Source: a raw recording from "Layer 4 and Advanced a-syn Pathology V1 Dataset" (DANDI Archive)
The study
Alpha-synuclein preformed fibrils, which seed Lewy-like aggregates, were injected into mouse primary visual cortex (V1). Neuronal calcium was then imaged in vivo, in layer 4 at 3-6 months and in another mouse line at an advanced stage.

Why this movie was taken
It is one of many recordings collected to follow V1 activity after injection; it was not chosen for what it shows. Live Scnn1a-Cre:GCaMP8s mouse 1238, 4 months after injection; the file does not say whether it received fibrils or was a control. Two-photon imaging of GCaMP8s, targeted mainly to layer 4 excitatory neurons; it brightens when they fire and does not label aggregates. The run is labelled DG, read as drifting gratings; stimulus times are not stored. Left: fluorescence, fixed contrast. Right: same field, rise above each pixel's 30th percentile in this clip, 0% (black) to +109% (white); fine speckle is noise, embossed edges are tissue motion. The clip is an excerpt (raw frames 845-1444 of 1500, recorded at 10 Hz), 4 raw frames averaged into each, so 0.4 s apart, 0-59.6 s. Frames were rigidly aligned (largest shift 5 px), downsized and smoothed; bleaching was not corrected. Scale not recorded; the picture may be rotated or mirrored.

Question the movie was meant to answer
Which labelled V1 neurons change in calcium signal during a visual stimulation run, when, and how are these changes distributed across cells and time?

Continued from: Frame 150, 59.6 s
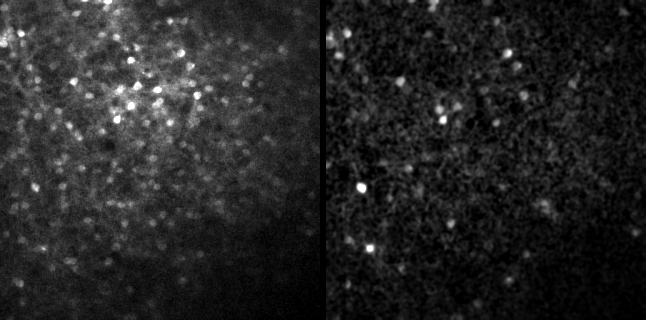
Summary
Layer 4 excitatory neurons in V1 combine thalamic and recurrent input; when they spike, calcium enters and GCaMP8s brightens. Activity here was sparse and kept changing hands. About ten scattered neurons were active at 0 s, and shared rises peaked near 3.6, 6.4, 11.2, 15.6, 19, 23.2, 28.0, 31.6 (weakly), 39.2, 42.8, 46.8, 51.6, 54.0 and 59.6 s. Near-silences separated several, as around 5.2, 8.8-10.0, 21.6, 32.4-32.8 and 41.6 s. Recruitment and decay were usually staggered. Some cells fired in separate bouts: an edge neuron on the opposite flank was strong at 35.2-40.8, 42.8-46.8 and 52.8-54.8 s. Others stayed raised for many seconds: one at the central group's lower edge remained high from about 46 to 59.6 s, probably through repeated spiking. Signal between somata rose and collapsed with most episodes. This fits shared dendritic and axonal drive: sideways movement did not follow the swings, and quiet somata brightened less than the tissue around them, so a simple brightness change is not enough. Focal shifts are not excluded. By 59.6 s another scattered set was active, including cells already raised at 0 s.

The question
The movie answers much of this. It shows which neurons change and when: scattered somata, with quiet labelled neighbours, rise in different combinations, as comparison of 0.0, 18.8, 28.8, 42.8 and 59.6 s shows. Single cells dominate at times (28.0-28.8 s, below the central group), while others recur, including the lower-edge cell raised at 0.0, 39.6, 42.8 and 59.6 s. Activity varies in both membership and duration.

It also gives indirect evidence of stimulus timing. The field signal has its strongest rhythm at 4.0 s, and its later half-cycle is brighter in 14 of the clip's 15 cycles, by about 10% at the average peak. Somatic onsets, corrected for surrounding signal, cluster there too: 38% fall in one fifth of the cycle. The same period of about 4.0 s is the strongest in five other recordings of this dataset, three of them from other mice, which a private arousal rhythm would not explain. A repeating grating schedule is therefore the likeliest pacemaker, but stimulus times are missing and the individual peaks jitter by a second or more. Orientation tuning and any effect of alpha-synuclein cannot be judged.

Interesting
1. The lower-edge neuron stayed raised for over 13 s, through three cycles of the shared signal. It could have unusually persistent input or raised excitability. Persistent calcium is fairly certain; its cause is not. Spike inference, repeated trials and targeted electrophysiology would test this, with a structural marker controlling for focus.

2. One opposite-flank neuron fired with different partners: two neighbours at 25.6-26.8 s and two others at 38.0-39.2 s, while the first pair stayed quiet. Local groups may therefore be reassembled by each stimulus rather than fixed. Position supports the identities well, but two events are few. Tuning maps and pairwise correlations across trials would test it.

3. The shared signal keeps a 4 s beat although the cells firing within it differ each time. In layer 2/3 of mouse V1, the signal between somata responds to gratings more reliably than neighbouring somata do (PMC5519560), and layer 4 may behave alike. Confidence in the beat is good, moderate for visual drive, and low for its source, because focus could still contribute. A stimulus log, a grey-screen run, pupil and locomotion recordings and a calcium-insensitive reference would settle it.

